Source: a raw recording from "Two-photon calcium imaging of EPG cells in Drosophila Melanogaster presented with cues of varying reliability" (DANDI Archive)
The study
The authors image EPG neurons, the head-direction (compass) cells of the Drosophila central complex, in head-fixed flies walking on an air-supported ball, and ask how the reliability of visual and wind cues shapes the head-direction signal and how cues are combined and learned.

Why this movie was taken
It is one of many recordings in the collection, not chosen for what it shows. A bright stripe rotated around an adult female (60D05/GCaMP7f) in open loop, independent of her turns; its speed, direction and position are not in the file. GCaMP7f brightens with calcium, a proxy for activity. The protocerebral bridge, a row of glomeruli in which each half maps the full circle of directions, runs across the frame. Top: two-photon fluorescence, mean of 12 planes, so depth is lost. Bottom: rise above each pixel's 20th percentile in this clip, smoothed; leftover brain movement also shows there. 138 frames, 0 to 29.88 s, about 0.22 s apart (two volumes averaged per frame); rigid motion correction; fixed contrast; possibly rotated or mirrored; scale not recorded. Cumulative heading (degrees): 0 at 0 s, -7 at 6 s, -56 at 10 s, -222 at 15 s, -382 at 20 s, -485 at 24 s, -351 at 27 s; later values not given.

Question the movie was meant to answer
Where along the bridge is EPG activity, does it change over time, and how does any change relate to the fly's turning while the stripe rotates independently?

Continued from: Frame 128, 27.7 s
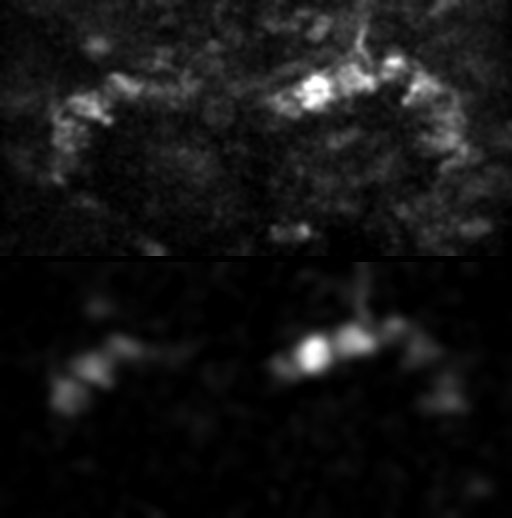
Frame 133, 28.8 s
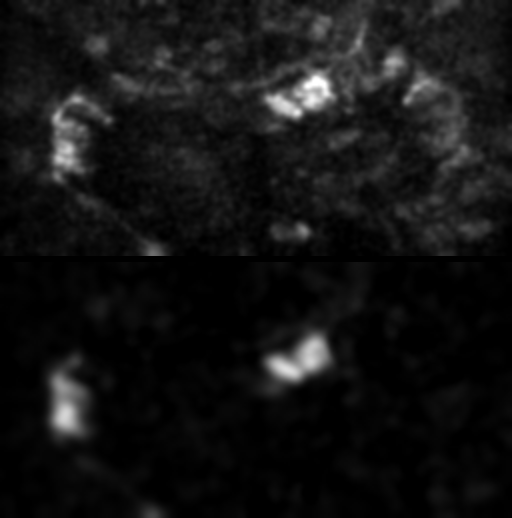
The EPG network narrows its bump at the wrap-around point, quickly at first and then with only slow drift. In the stronger half, calcium in the third glomerulus and weaker activity beyond it largely clear by 28.1 s while the first rises beside the leading second. This pair then holds until the second dims at 28.8 s, leaving the first nearly equal, with a faint hint of midline recruitment. The other half drops its inner glomeruli and peaks ever closer to its lateral end, so both copies match. Inhibition recruited by the bump probably silences the rest, including the weak glow at the stronger half's own lateral end. The process and spot beyond the other half's lateral end brighten again, as at 17.4 and 22.7 s.

Similar pairs near 5.2, 10.9, 17.0 and 22.7 s put this recurrence at about 5.8 s, consistent with a steadily rotating stripe, though its motion and the fly's current turning are unknown.

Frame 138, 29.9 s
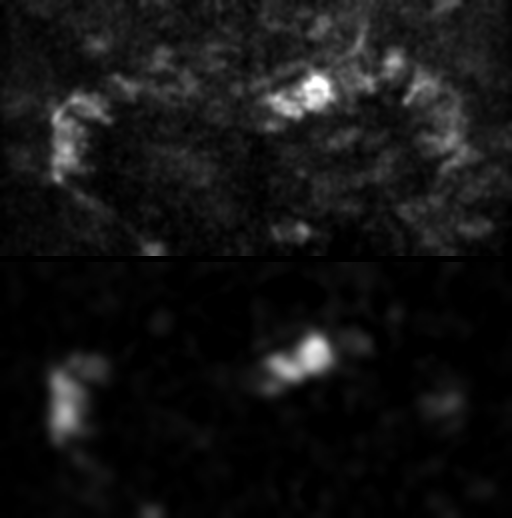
The EPG bump loosens at the wrap-around point once more, and the clip ends before it commits to a direction. In the stronger half, the second glomerulus fades until 29.4 s, leaving the first leading with weak recruitment of its midline neighbour. The second recovers sharply by 29.7 s and leads by 29.9 s, when faint calcium reaches the third and cells at the lateral end. The other half's lateral peak dims as a glomerulus farther toward the midline lights, so both copies match. Inhibition is probably loosening as drive to another direction grows, but no new bump has won.

The second overtook the first in this way near 6.6, 12.3, 18.1 and 24.0 s. Three of those departures fell back outward and the last crossed the wrap, so the same stage does not fix the outcome. The cycle recurs every 5.7-5.9 s through turning of either sign. Across the clip, this favours a rotating stripe setting the rhythm, with self-motion perhaps influencing how the bump leaves the wrap. Proof would need the stripe's position and turning after 27 s.

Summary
EPG neurons hold the fly's heading as one activity bump, displayed twice along the protocerebral bridge. From other work, excitation and inhibition maintain the bump, while turning signals and visual ring neurons move it. GCaMP7f calcium showed matched copies throughout, one usually stronger. The bump began near the map's wrap-around point, crossed it by about 2 s amid weak, widespread activity, then moved glomerulus by glomerulus back to the wrap by 5.2 s. The cycle then repeated: the bump left the wrap, appeared at the stronger half's fourth and fifth glomeruli, and swept back toward the midline (8.5-10.9, 14.2-17.4, 20-22.7 and 25.5-28.8 s). Returns always ran the same way, probably through local recruitment with inhibition behind. Departures differed. At 1-2 and 24.5-25.5 s the bump went across the wrap, completing a circuit. At 6.6-8.3, 12.9-13.7 and 18.3-19.4 s it fell back about 170-190°, mostly with old and new peaks coexisting. Equivalent stages recurred every 5.7-5.9 s. At 29.9 s another departure was starting, its direction undecided.

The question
Partly answered. EPG activity occupies matching places in both halves and changes continually: near the midline plus the opposite lateral end at 5.2, 17.4 and 29.9 s, but in the stronger half's lateral arm and the other half's medial arm at 8.5, 14.2, 20.1 and 25.5 s. It does not simply follow turning. Successive sweeps passed the same point 5.8, 5.9, 5.8 and 5.8 s apart, although the fly turned about -65°, -170° and -190° in the first three intervals and had a net positive turn in the part of the fourth with known headings. In another recording from this fly, which turned little, the bump ran the opposite way along the bridge with a period near 1.9 s, and two recordings from another fly repeat at about 1.9 and 3.9 s, so the rhythm changes between trials. This strongly favours the stripe as main driver, although its position is not recorded. Turning may still matter at the wrap: the bump fell back during negative turning and crossed when turning was slight or positive.

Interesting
1. Departures from the wrap are less continuous than returns and have two outcomes. The stripe might be hard to see there; related arenas leave a panel out behind the fly (PMC9729112, PMC12724720). Self-motion could then decide: the three fall-backs came with heading changes of about -23° to -70°, the two crossings with about +6° and +26°. In another fly's closed-loop recording, negative turns move the bump in the fall-back direction, assuming matching orientation. High confidence in the asymmetry, low to moderate in the cause (five events). Test: log stripe position, rotate it both ways and impose turns as the stripe passes behind.

2. The fifth glomerulus partly recovered at 21.2 s, and the fourth and fifth at 27.3 s, while the third led. The old direction may retain visual or self-motion drive. Low to moderate confidence, since movement could contribute. Test: record ring neurons, PEN and EPG cells together, in darkness and with stationary stripes.

3. The third glomerulus's neurite followed it by nearly a second and outlasted it on every return with a full record (for example 4.8-5.2, 16.6-17.0 and 22.2-22.9 s), perhaps through slower calcium clearance in the fibre or signal from another overlapping neurite. High confidence in the delay, low in the cause. Test: single-cell labelling with simultaneous voltage and calcium imaging.

